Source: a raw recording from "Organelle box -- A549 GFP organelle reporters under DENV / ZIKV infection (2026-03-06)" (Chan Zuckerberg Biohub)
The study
Live A549 human lung adenocarcinoma cells, each well carrying one GFP-tagged organelle marker, were imaged in 3D every 6 h on a spinning-disk confocal, either uninfected (two replicate wells) or infected with Dengue or Zika virus.

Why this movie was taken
It is one of 17 uninfected control fields for this marker (wells A4 and B4; this one is A4), for comparison with Dengue (9 fields) and Zika (8 fields). It was not chosen for what it shows. Left: GFP-tagged ATG101, a marker for autophagosome formation sites, as a maximum projection that may not span the cells' whole depth; gamma 0.7, fixed contrast, brightest parts can saturate. Right: label-free phase of the same field, one plane, reconstructed from brightfield. No nuclear or membrane stain is shown. 0.353 µm per pixel; fluorescence is reduced in size. Only 4 frames, at 0, 6, 12 and 18 h after the first, so cells can move, divide or detach unseen between frames. No correction for bleaching, drift or focus was added. Fields of one well may overlap and are not independent replicates.

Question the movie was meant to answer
Without virus, how do the ATG101 signal and the cells' number, shape and arrangement compare across 18 h, and does anything change?

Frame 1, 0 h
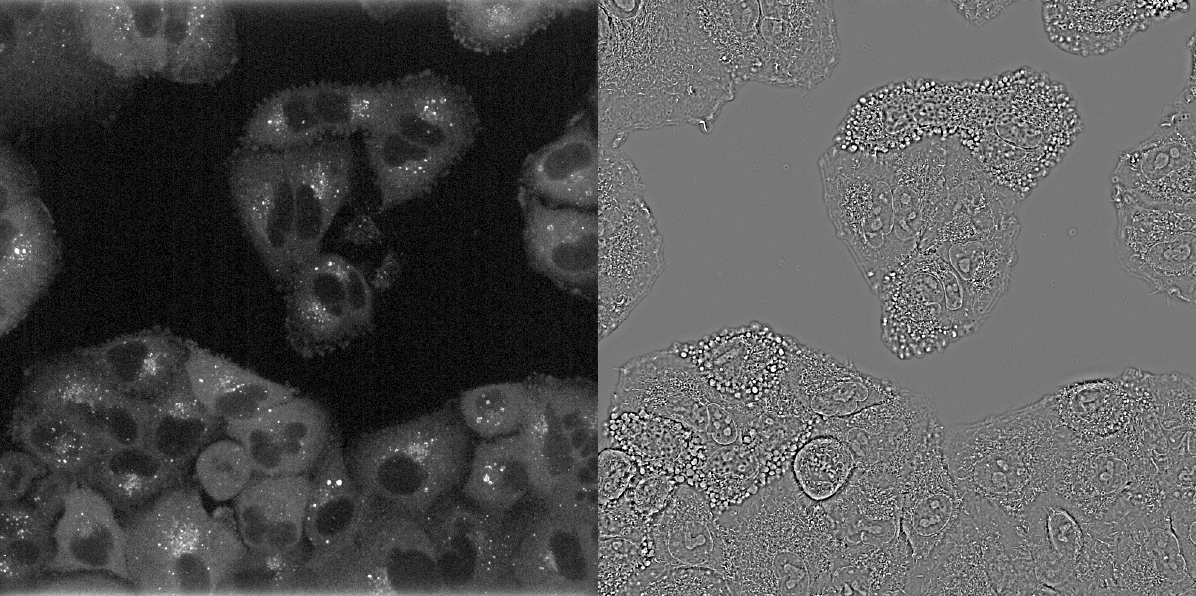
These are A549 cells, an epithelial line from a lung adenocarcinoma, growing as cohesive islands separated by bare substrate. ATG101 binds ATG13 in the ULK1 kinase complex with FIP200. In other cells this complex is mostly dispersed in the cytosol, and when nutrient or stress signals release it from inhibition it gathers at ER-associated sites where autophagosomes begin. Diffuse GFP therefore reports the dispersed pool, and puncta are candidate initiation sites. This uninfected field tests how much both vary without virus, as cells grow and use up their medium.

At the start, most cells hold a hazy cytosolic pool that is low in the nuclei, plus puncta clustered beside the nucleus. Basal autophagy could produce these, but the largest, brightest spots may be aggregates or autofluorescent lysosomes; one still frame cannot measure flux. Expression is uneven: in the central island, phase shows spread cells where GFP is nearly absent, so those cells probably carry little marker.

The cells also differ in physiology. Some are covered in refractile beads about 1–2 µm across, while their neighbours are flat and finely textured. Along the free margins GFP fills small outward lobes where the beads lie, so many are probably membrane blebs, though vacuoles or lipid droplets could add to those over the cell body. One cell in the lower sheet has rounded up, which could mean mitosis or early detachment. Bare substrate, about 30% of the field, remains for the islands to spread into.

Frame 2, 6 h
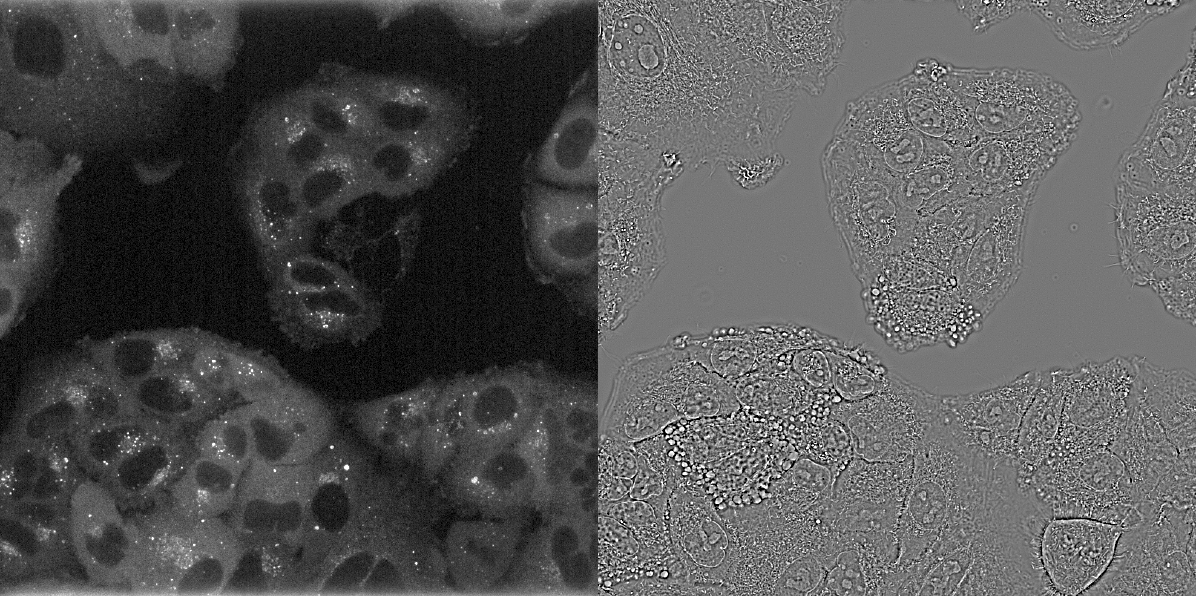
The rounded cell in the lower sheet was most likely in mitosis. At 0 h its marker filled the whole cell around a faint dark centre, with no clear nucleus; now two adjacent cells with similar GFP levels and compact nuclei lie there, probably its daughters. Each has bright perinuclear puncta, whereas the rounded cell had only faint ones. In other cells CDK1 takes over from mTORC1 and represses autophagy initiation until division ends [PMC7138195], although another group finds that CDK1 promotes autophagy in mitosis [PMC7282624]; the puncta may have re-formed after division. A second cell, at the lower right, has drawn in and left retraction fibres. It too has lost its clear dark nucleus and nucleoli and has few, faint puncta, so it has probably entered mitosis.

The beaded state proves reversible. Most of the central island's beaded cells have flattened and smoothed, keeping about the same number of nuclei, as have some in the lower sheet. The island's tip and one patch of the lower sheet are still beaded.

Perinuclear ATG101 puncta persist without a field-wide surge, at about 17–18 per 1000 µm² of cell area in both frames. Very bright spots remain near their earlier site; ATG13 puncta at initiation sites last only about 3 minutes [PMC7138195], so aggregates or lysosomes are likelier.

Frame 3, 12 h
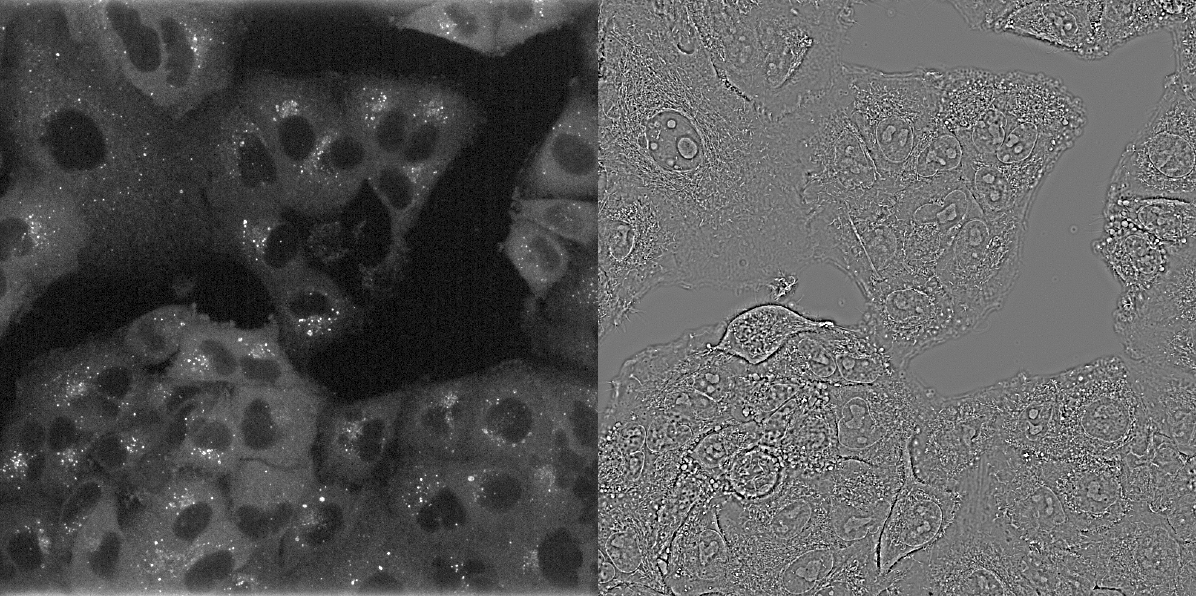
The free space is closing mainly because cells spread and migrate into it; bare substrate has fallen from about 24% to 14% of the field. The very large, thin cell at the upper left has moved its nucleus about 35 µm and extended a broad lamella to the central island, so the two now meet. The island's lower tip has also flattened and reached the sheet below. Rac- and Arp2/3-driven actin assembly probably powers these fronts.

The migrating cell carries dim, diffuse ATG101 and scattered puncta, while most neighbours keep clusters beside their nuclei. Its thinness could explain both, so this need not mean less autophagy. The island's nearly GFP-free cells remain so, supporting a lasting expression difference.

Division continues. Within the beaded patch of the lower sheet a cell has rounded up; its GFP shows no nucleus and few puncta, and phase shows rod-like bodies inside, so it is probably in mitosis. The contracted lower-right cell is gone; flat cells occupy its site, with a pair of small nuclei that could be its daughters'. The island's tip has smoothed, while its upper edge is finely beaded and two small right-hand cells are now beaded. Crowding brings no field-wide rise in puncta, still about 18 per 1000 µm² of cell area.

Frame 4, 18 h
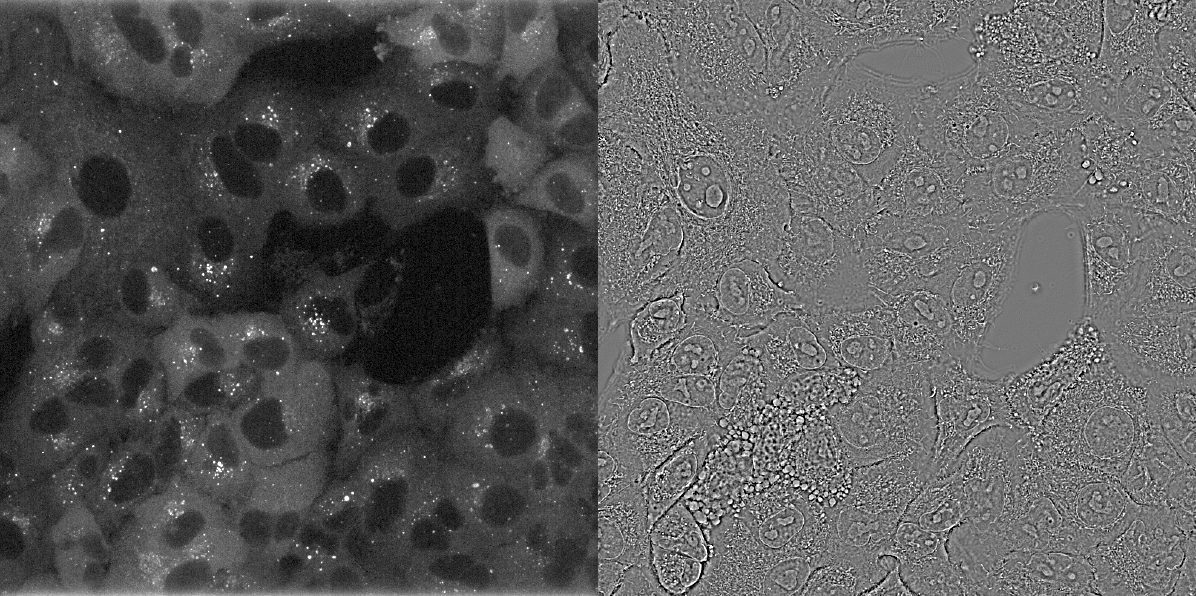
The cells have nearly joined into one sheet, with bare substrate down to a few per cent. The central island's upper cells spread across the channel to the right-hand group, leaving two small enclosed gaps in phase and a remnant at the left edge; the dark GFP area is larger because the nearly GFP-free cells still border one gap. The island keeps about eight marker-positive nuclei, now more spread out, so migration and spreading closed this space rather than division within the island. The large thin cell's nucleus also moved about 19 µm toward the island.

Division did occur elsewhere: a bright cell low in the lower sheet, with one notched nucleus until 12 h, is now a compact pair with a sharp boundary between two nuclei, probably newly separated daughters.

Blebbing has shifted again: the island's upper edge has smoothed, but part of the lower sheet is coarsely beaded, as it was at the start. Nuclei and ATG101 puncta persist there, and a cell in this patch was probably in mitosis six hours earlier. This favours blebbing over advanced apoptosis, though early death remains possible.

Most cells keep perinuclear puncta, including the island's tip cell. Two right-hand cells are bright and diffuse with few puncta, perhaps because they are thicker. Across 18 h, arrangement changed strongly while ATG101 puncta stayed near 18 per 1000 µm² of cell area; brief initiation bursts would be missed.

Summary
These uninfected A549 cells turn separate islands into a nearly continuous sheet while ATG101 keeps much the same distribution. ATG101 belongs to the ULK1 kinase complex, which in other cells shifts from a cytosolic pool to sites where autophagosomes begin. Most cells here show both diffuse GFP and perinuclear puncta at all four times, compatible with basal autophagy, though some puncta may be aggregates or lysosomes.

At 0 h the islands stand apart, and one rounded cell is probably in mitosis; by 6 h two likely daughters with perinuclear puncta lie in its place. Other cells look mitotic at 6 and 12 h, and a bright cell has become a daughter-like pair by 18 h. By 12 h a large thin cell has migrated and met the central island, whose tip has reached the lower sheet. By 18 h the island has spread to the right-hand group, leaving small gaps. Its marker-positive nuclei stay near eight, so migration and spreading closed this space. Surface beading, probably blebbing, comes and goes in many cells, while one neighbourhood of the lower sheet has beaded cells in every frame.

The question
The movie answers this partly. Cell arrangement and shape clearly change: bare substrate falls from about 31% of the field to 24%, 14% and then roughly 3%, with cells flattening, rounding and blebbing along the way. Nuclei counted by eye rise from roughly 45 to nearly 70. Some divisions contribute, but entry across the edges, multinucleate cells and unseen divisions prevent a proliferation rate. The ATG101 pattern shows no field-wide shift: detectable puncta stay at about 17–19 per 1000 µm² of cell area, and typical cell brightness changes by about 5%, with no sign of strong bleaching. The brightest puncta rise slightly at the end, from 3.3 to 4.2 per 1000 µm², without a matching rise in two other uninfected fields, one from each well. Spreading or focus could still mask modest changes, six-hour gaps miss brief initiation events, and one field cannot represent both wells or establish a difference from infection.

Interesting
1. Blebbing-like beading changes from cell to cell. The island's upper cells are beaded at 0 h, smoother at 6 h, partly beaded at 12 h and smooth at 18 h, and a cell in the beaded patch of the lower sheet appears to enter mitosis. Reversibility is clear; fluctuating cortical contractility is a moderate-confidence guess. Minute-scale imaging with membrane and caspase reporters, with or without ROCK inhibition, would separate this from vacuoles or early death.

2. Three mitotic-looking cells, at 0, 6 and 12 h, have few and faint puncta, whereas the likely daughters seen at 6 h have bright ones. Mitotic repression of autophagy initiation, reported in other cells [PMC7138195] but disputed [PMC7282624], could explain this. Confidence is low to moderate: the cells are few, and rounding alters the projection. Dense time-lapse with a chromatin marker and FIP200 or ATG13 would test it.

3. The large thin cell has an unusually large nucleus, about 22 by 18 µm, with prominent nucleoli, yet its nucleus travels roughly 54 µm in two steps from 6 to 18 h. It could be polyploid or senescent-like, or simply very flat; confidence is low. DNA content, nuclear volume and senescence markers would distinguish these.

